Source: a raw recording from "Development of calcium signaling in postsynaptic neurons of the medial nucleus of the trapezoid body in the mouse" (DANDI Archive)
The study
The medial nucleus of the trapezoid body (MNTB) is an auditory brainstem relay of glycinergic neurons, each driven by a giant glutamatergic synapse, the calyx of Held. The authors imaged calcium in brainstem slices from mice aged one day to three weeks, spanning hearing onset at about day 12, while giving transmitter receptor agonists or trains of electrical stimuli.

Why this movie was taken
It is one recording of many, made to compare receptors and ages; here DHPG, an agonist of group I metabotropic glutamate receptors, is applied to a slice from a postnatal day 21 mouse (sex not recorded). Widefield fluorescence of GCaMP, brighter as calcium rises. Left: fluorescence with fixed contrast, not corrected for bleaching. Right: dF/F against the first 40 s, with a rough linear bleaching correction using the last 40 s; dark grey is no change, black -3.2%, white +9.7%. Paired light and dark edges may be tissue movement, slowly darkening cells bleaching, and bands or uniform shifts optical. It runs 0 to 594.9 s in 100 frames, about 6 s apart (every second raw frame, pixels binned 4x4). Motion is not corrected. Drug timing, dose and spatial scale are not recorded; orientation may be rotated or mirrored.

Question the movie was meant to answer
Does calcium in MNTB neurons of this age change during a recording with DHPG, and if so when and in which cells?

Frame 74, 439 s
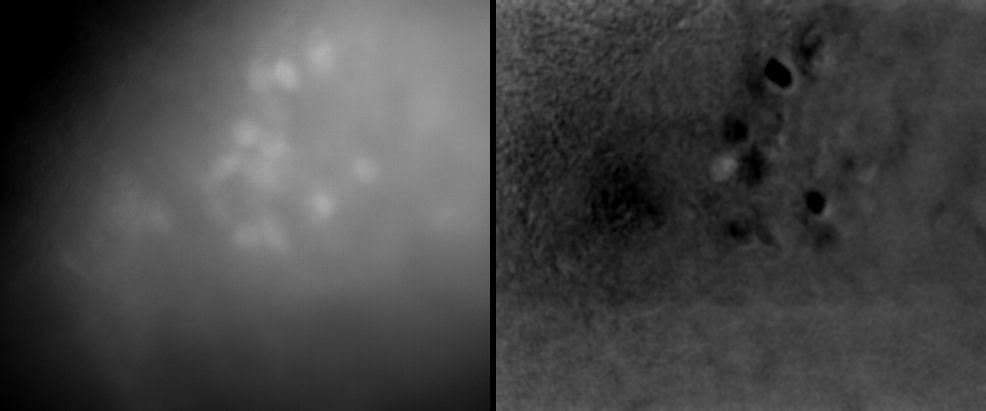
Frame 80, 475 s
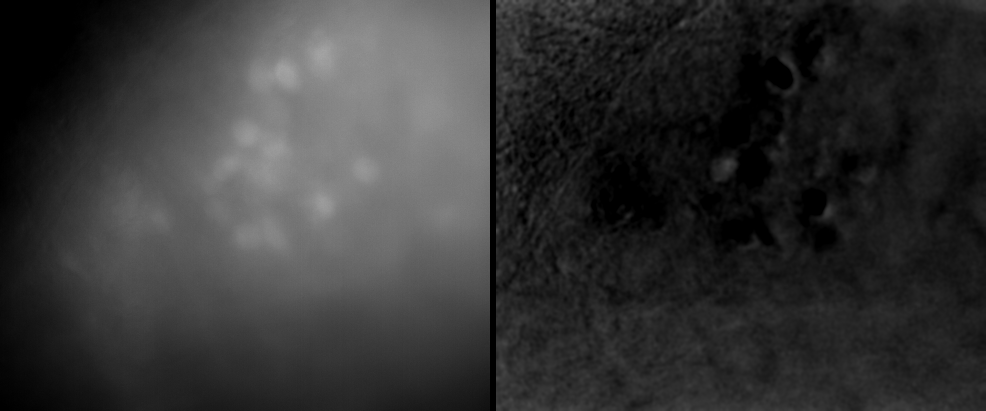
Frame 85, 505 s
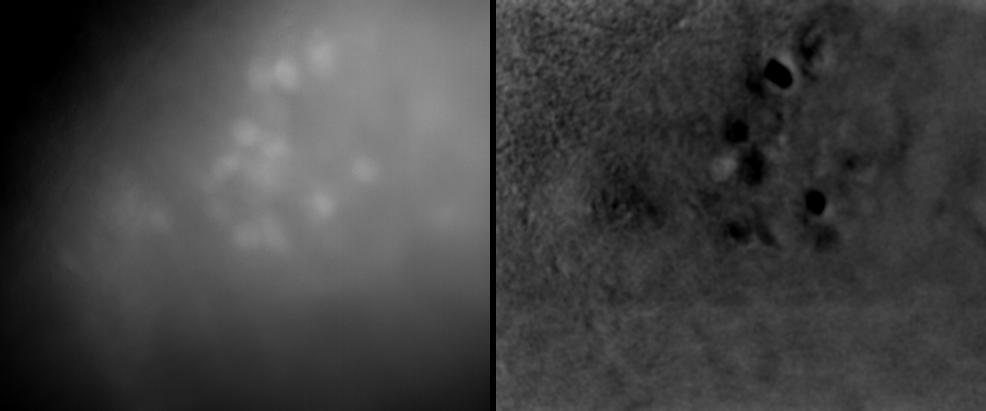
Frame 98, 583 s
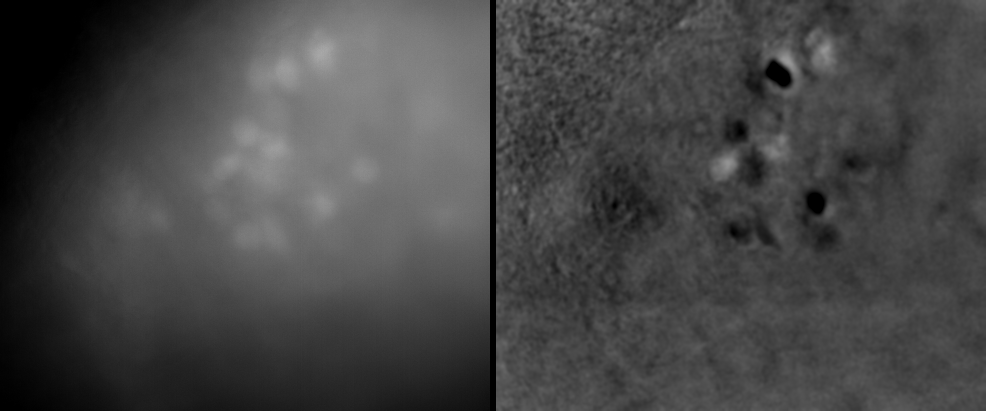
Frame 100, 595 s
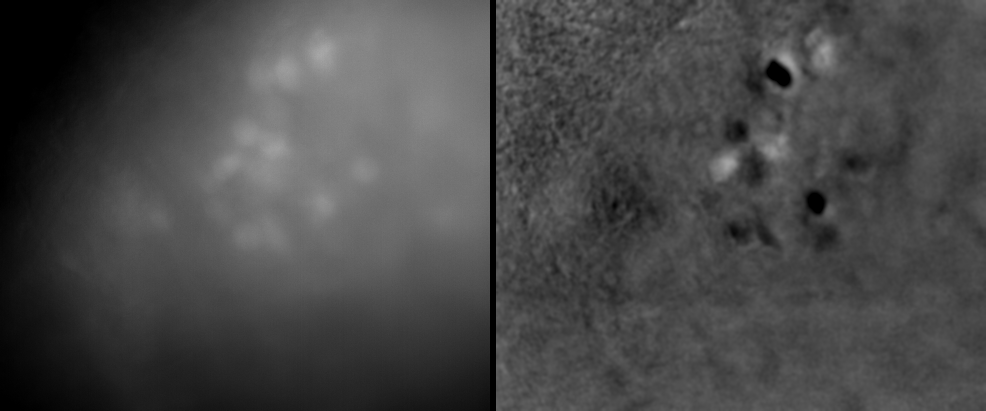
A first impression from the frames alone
Three separated MNTB somata turn upward almost together near the end while their neighbours stay dark. Seen in frames: between about 541 and 553 s the first responder leaves its plateau, a second cluster soma accelerates, and the uppermost neuron becomes a light patch. All three are still raised at 595 s. The lower pair, the lower bright soma and the dark soma between the two cluster responders do not join. The gains fill somata while the slice is nearly still. Inference: near-synchrony in a minority of non-touching cells suggests a shared trigger acting on unequally sensitive neurons, such as late drug arrival, common drive, a bath change or light stress. In other neurons group I mGluRs release stored calcium through Gq and IP3, but the unknown drug timing prevents assigning these rises to DHPG.

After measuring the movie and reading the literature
A few auditory neurons brighten late, one by one
In the last minute of a ten-minute recording, 3 of 42 cell-like spots in an auditory brainstem slice brightened within about 20 seconds of each other, and 1 of 68 and 1 of 52 did so in two other animals' slices; what makes these few cells brighten, and whether they share a trigger, is untested.

The cause is undecided: there is no vehicle slice, drug time stamp, blocker test in this slice or viability marker. What follows separates the seen event from guesses about it.

Seen: in the last minute, 3 of 42 soma-like spots in this P21 slice brighten by more than 0.8% of local background and 39 do not. They are the three cells the first reader named, and an unbiased map finds the same three. The rise is in the uncorrected panel: signal above local background grows by about 21, 28 and 41%. It survives registration. Light summed over a wide aperture also rises in all three and falls in two controls, which refocusing alone would not give, although profiles narrow by 1-4%. A calcium rise is therefore the likely reading but remains an inference from one-colour widefield data.

"Almost together" needs narrowing. The uppermost cell turns at about 545 s and the second cluster cell at about 562 s, beyond fitted limits; the first responder lies between, loosely fixed in one panel. The first responder had already risen alone at 374 s, and the second had crept up for minutes.

Does this need a shared trigger? Evidence is mixed. Counting all five candidate onsets, three within 20 s arise by chance in 11-16% of draws, but one candidate is doubtful; counting only the late three gives 1.3%, a choice made after seeing them. Other slices show the same kind of event: 1 of 68 spots in another P21 animal, at 550 s, and 1 of 52 in a P14 animal, at 560 s, with another cell there at 476 s. That supports an ordinary, sporadic event. Against it, this slice has more late risers (3/42 versus 2/120), and the strongest late onsets in three animals fall at similar clock times. Three further movies could not be judged.

The source paper averages 8-12 cells and reports P21 DHPG responses as largely absent after three-minute applications. A field-wide step at about 140-340 s may mark the drug; if so, the late rises follow by about 200 s. Stochastic delayed calcium deregulation is known in cultured neurons, and calcium-filled injured neurons in acute slices. I weakly favour sporadic loading of stressed cells, about 45%, over a shared late trigger (23%), delayed DHPG effect (20%), artefact (7%) and cell-to-cell spread (5%). Seen are five late-rising spots in three animals; a mechanism is not.

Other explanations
1) Shared late trigger (bath, flow, temperature, common drive), about 0.23. For: points a-c above. Against: 39 of 42 spots do not join; the background trace has no step confined to 541-563 s; U and B differ by about 20 s; A was already raised from 374 s. Untested: perfusion and temperature logs. 2) Delayed consequence of DHPG, about 0.2. For: all three assessable movies had DHPG. Against: the paper finds the response largely absent at P21 and uses 3 min of drug; if the field-wide step at about 140-340 s marks the drug, which is inference, the late rises come about 200 s after it. Untested: drug time and blockers. 3) Artefact of motion, focus or the display correction, about 0.07. Against: uncorrected panel, registration, summed light and flat or falling controls. For: profiles shrink by 1-4%, so a small local depth change may contribute; widefield cannot exclude it. 4) Spread from cell to cell, about 0.05. In the P14 slice the risers lie in a line; in the main movie the farthest cell is not last.

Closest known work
Nearest: PMC9313431 (opened in passages), cultured rat cortical neurons after glutamate: delayed calcium deregulation of individual neurons is stochastic in time, can follow the end of stimulation, and is occasionally spontaneous. Same: sustained, staggered rises in some neurons. Differs: culture, NMDA receptors, high glutamate, mitochondrial readout. PMC11232372 (opened in passages): acute neonatal cortex slices hold calcium-filled GCaMP neurons linked to injury. Same: GCaMP slice, calcium-loaded minority. Differs: neonatal cortex, hours, no single-cell onset times in the passages read. PMC13679670 (source, opened): same preparation, averages. PMC5735122 and PMC3197673 (not opened, abstract openings): DHPG store mechanisms, leads only. Left as new: only that a few MNTB spots do this late in DHPG recordings, with these times.

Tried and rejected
Display or bleaching correction as the source: the rises are in the uncorrected panel. Motion: registration keeps them. Refocusing alone: summed light rises in all three and falls in two controls. The jump of dark cells at 460-495 s in right-panel traces is clipping at the -3.2% display floor, absent on the left. Selection: excerpting (every second raw frame, 4x4 binning, 8-bit) limits onset precision to about 6 s but cannot create a rise in selected somata; the recording ends at 595 s, so whether the rises recover is unknown; choosing this excerpt because it looked synchronous inflates the coincidence. Blob maps of rec_16244222, rec_16244156 and rec_16244308 were unusable. Early spots in rec_16244159 at about 330-350, 400-430 and 490-510 s are weak: that slice drifts and they were not tested for focus, so I no longer rest the argument on them. The P14 movie has strong bands and noise.

